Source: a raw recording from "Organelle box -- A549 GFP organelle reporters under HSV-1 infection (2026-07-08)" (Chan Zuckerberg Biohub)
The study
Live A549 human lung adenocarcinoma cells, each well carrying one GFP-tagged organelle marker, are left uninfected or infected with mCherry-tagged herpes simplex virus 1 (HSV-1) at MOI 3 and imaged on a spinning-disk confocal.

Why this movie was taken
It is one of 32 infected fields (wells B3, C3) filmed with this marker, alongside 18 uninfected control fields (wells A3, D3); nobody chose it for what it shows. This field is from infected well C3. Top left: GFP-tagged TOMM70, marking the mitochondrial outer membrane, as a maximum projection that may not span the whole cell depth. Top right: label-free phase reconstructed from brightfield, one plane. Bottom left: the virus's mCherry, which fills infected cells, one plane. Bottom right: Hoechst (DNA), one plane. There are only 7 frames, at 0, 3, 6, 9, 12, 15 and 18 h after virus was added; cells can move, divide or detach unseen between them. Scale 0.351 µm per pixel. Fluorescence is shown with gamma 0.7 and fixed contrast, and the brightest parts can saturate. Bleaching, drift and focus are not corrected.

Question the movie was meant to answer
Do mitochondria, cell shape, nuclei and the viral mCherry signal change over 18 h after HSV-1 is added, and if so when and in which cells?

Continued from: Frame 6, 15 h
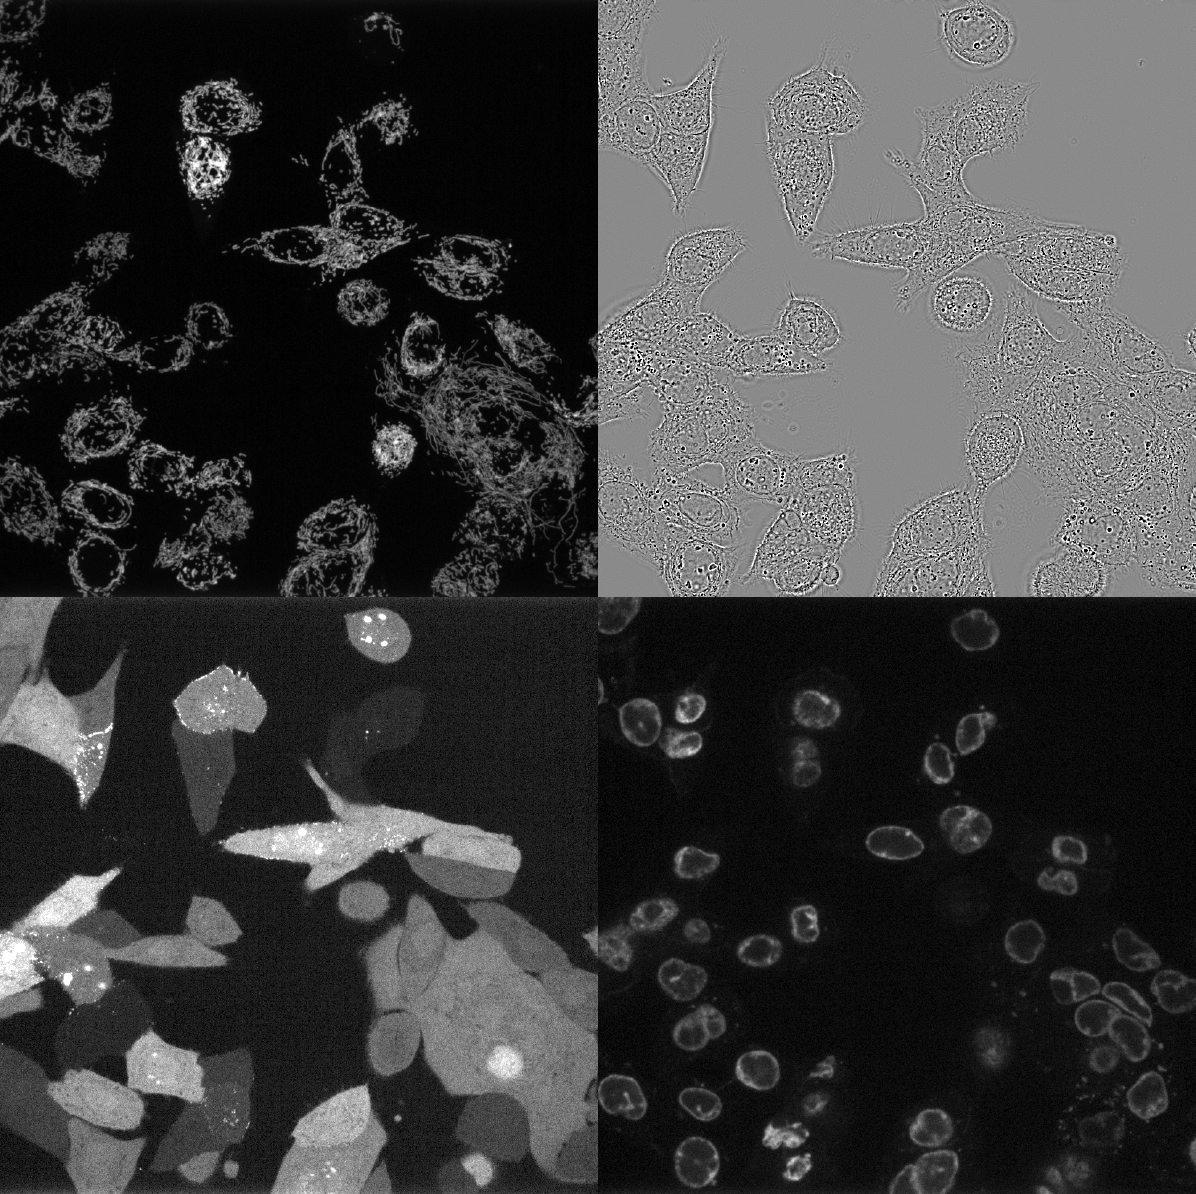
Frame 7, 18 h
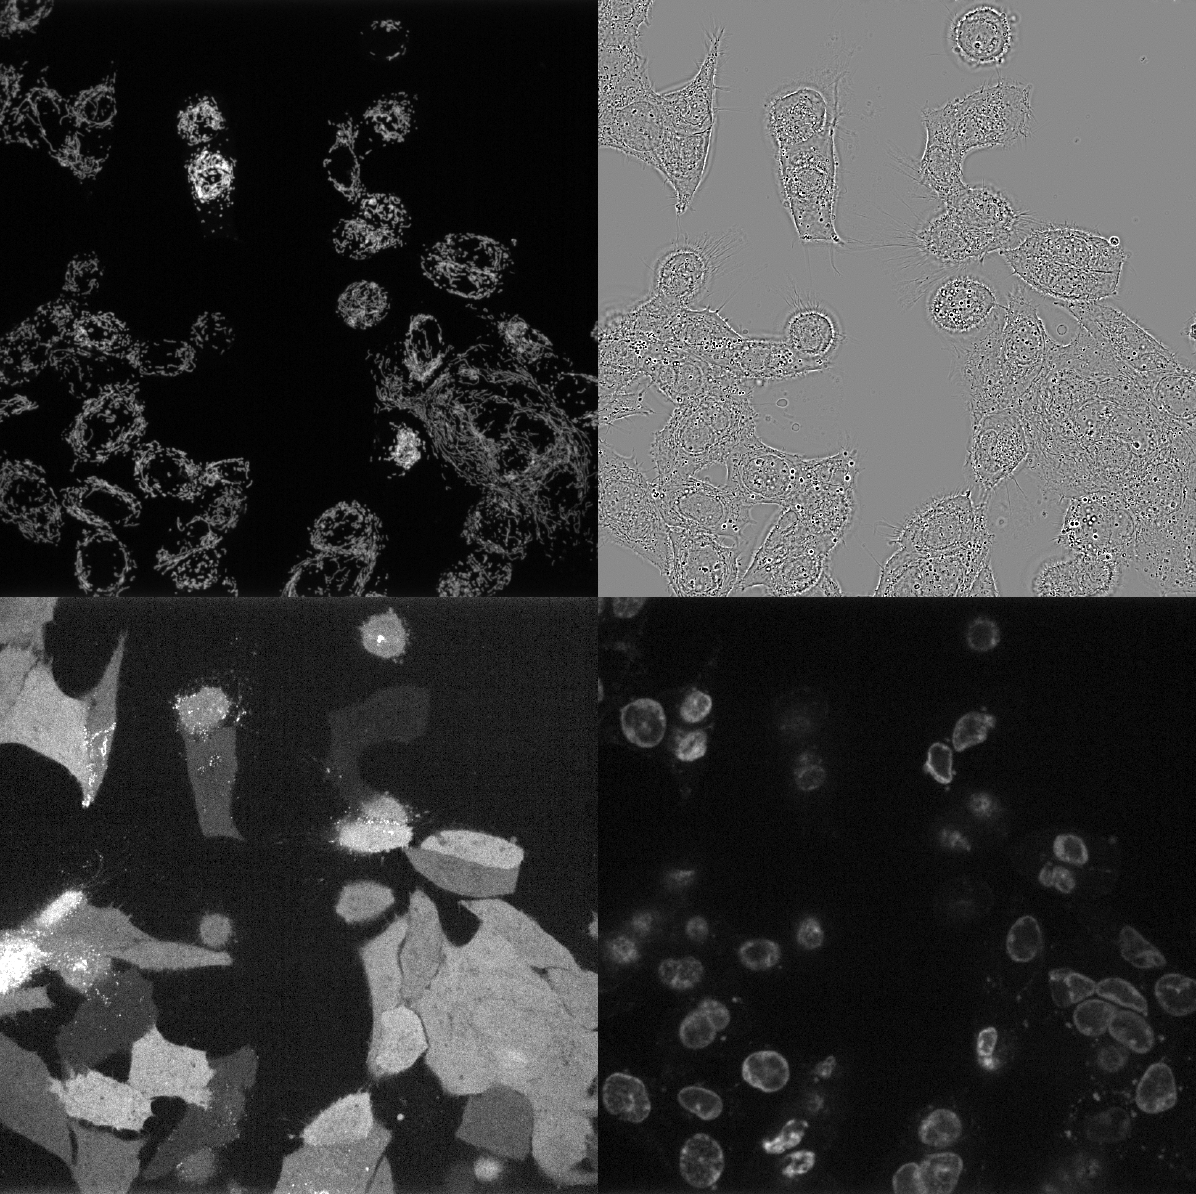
Infected cells are now losing their grip on the substrate, though not simply in order of viral signal. The spindle-shaped pair above the gap has pulled in its long arms and collapsed into a compact mound, with thin retraction fibres still marking its former reach. Two mid-left cells have rounded with similar fibres; one is clearly mCherry-positive, but the other had no detectable mCherry at 15 h and has little now, despite its earlier rim-bright nucleus, while many brighter cells stay attached. HSV-1 remodelling of actin and adhesions could explain this. The pair's nuclei have largely left the Hoechst plane, and its two cells keep distinct mCherry levels, further weakening fusion between them.

The contracted upper-left cell has left mCherry puncta scattered outside its body, probably surface-bound virus stranded on fibres or shed. Its dimmer neighbour has gained puncta, made there or acquired. In the top cell, four nuclear foci have become one main cluster, through merging or a shift in focus. In the sheet, the bright body has faded toward its surroundings while its small nucleus remains, as expected if its contents mixed in.

The round cell beside the sheet has partly re-spread undivided, so rounding is not always terminal; its DNA is compact and its mitochondria are clumped to one side. Mitochondria look shorter in several lower-left cells, while the strongly mCherry-positive sheet still holds filaments, so mitochondrial shape does not simply follow viral signal.

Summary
HSV-1 progressively takes over these A549 cells, out of step from cell to cell. mCherry is absent at 0 h and nearly so at 3 h, while cells are still dividing and many mitochondria lengthen. By 6 h the reporter fills about half a dozen cells, by 9 h most of the layer, and by 12 h nearly all cells, at very unequal levels. Cells narrow and separate from 6 h, partly before mCherry is detectable. From 6 h in two positive cells, and across much of the layer by 15 h, DNA gathers into bright rims around darker interiors, probably because viral replication compartments push host chromatin outward. Between 6 and 12 h several lower-right cells become one multinucleate sheet, probably by virus-driven fusion. Puncta collect at tips and borders from 9 h, with nuclear foci from 12 h that grow by 15 h, possibly sites of viral assembly. By 18 h several cells have rounded on retraction fibres, plausibly through loss of adhesion and actin remodelling, yet most remain attached. Mitochondria shorten in some cells but stay filamentous in the sheet.

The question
Largely yes. mCherry rises clearly from 6 h, becomes widespread at 9–12 h and keeps rising in most cells to 15–18 h. Nuclei change from textured to rim-bright from 6 h, first in early mCherry-positive cells and in the sheet by 12–15 h. Shape changes from 6 h: cell cover falls from about two thirds of the field to just over half, with late rounding clearest at 18 h in the spindle-shaped pair and mid-left cells, though some round cells re-spread. Mitochondria lengthen by 3 h, then shorten by 12–18 h in the pair and several lower-left cells, but not in the sheet; TOMM70 signal roughly halves across the field, through loss of label or because cells contract, round or leave the projection. Three uninfected fields from two wells show no mCherry, no spread of chromatin rims, no early lengthening and no TOMM70 decline, and their layers keep spreading, while two other infected fields follow this one. These changes therefore belong to the infected wells rather than to imaging or handling, although effects of the inoculum are not excluded. Three-hour gaps hide the exact onsets.

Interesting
1. Two connected cells above the gap have hollow nuclei from 9 h with barely detectable mCherry, and a mid-left cell develops a rim-bright nucleus, shortens its mitochondria and finally rounds with almost none. Viral DNA replication may outpace reporter production, or the rims may have another cause. The mismatch is clear; its cause is uncertain. Staining for ICP8 and a late protein, with and without a viral polymerase inhibitor, would test this.

2. The sheet gathers about five nuclei inside one mitochondrial network and nearly uniform mCherry, where separate cells lay at 6 h; another infected field of this well shows a similar unit. Fusion is likely. A bright body about 11 µm wide around a small nucleus at 15 h largely fades by 18 h while the nucleus remains, perhaps a further cell mixing its contents, though an overlying cell or focus could explain it. Membrane labelling, frequent z-stacks and photobleaching would test both.

3. Puncta line one upper-left border from 9 h, near-continuously at 15 h, and lie outside a contracted neighbour at 18 h. Junction-directed export followed by stranding of surface virus is moderately likely. Surface glycoprotein staining without permeabilization, or electron microscopy, could identify virions; plating labelled infected cells with uninfected ones would test transfer.

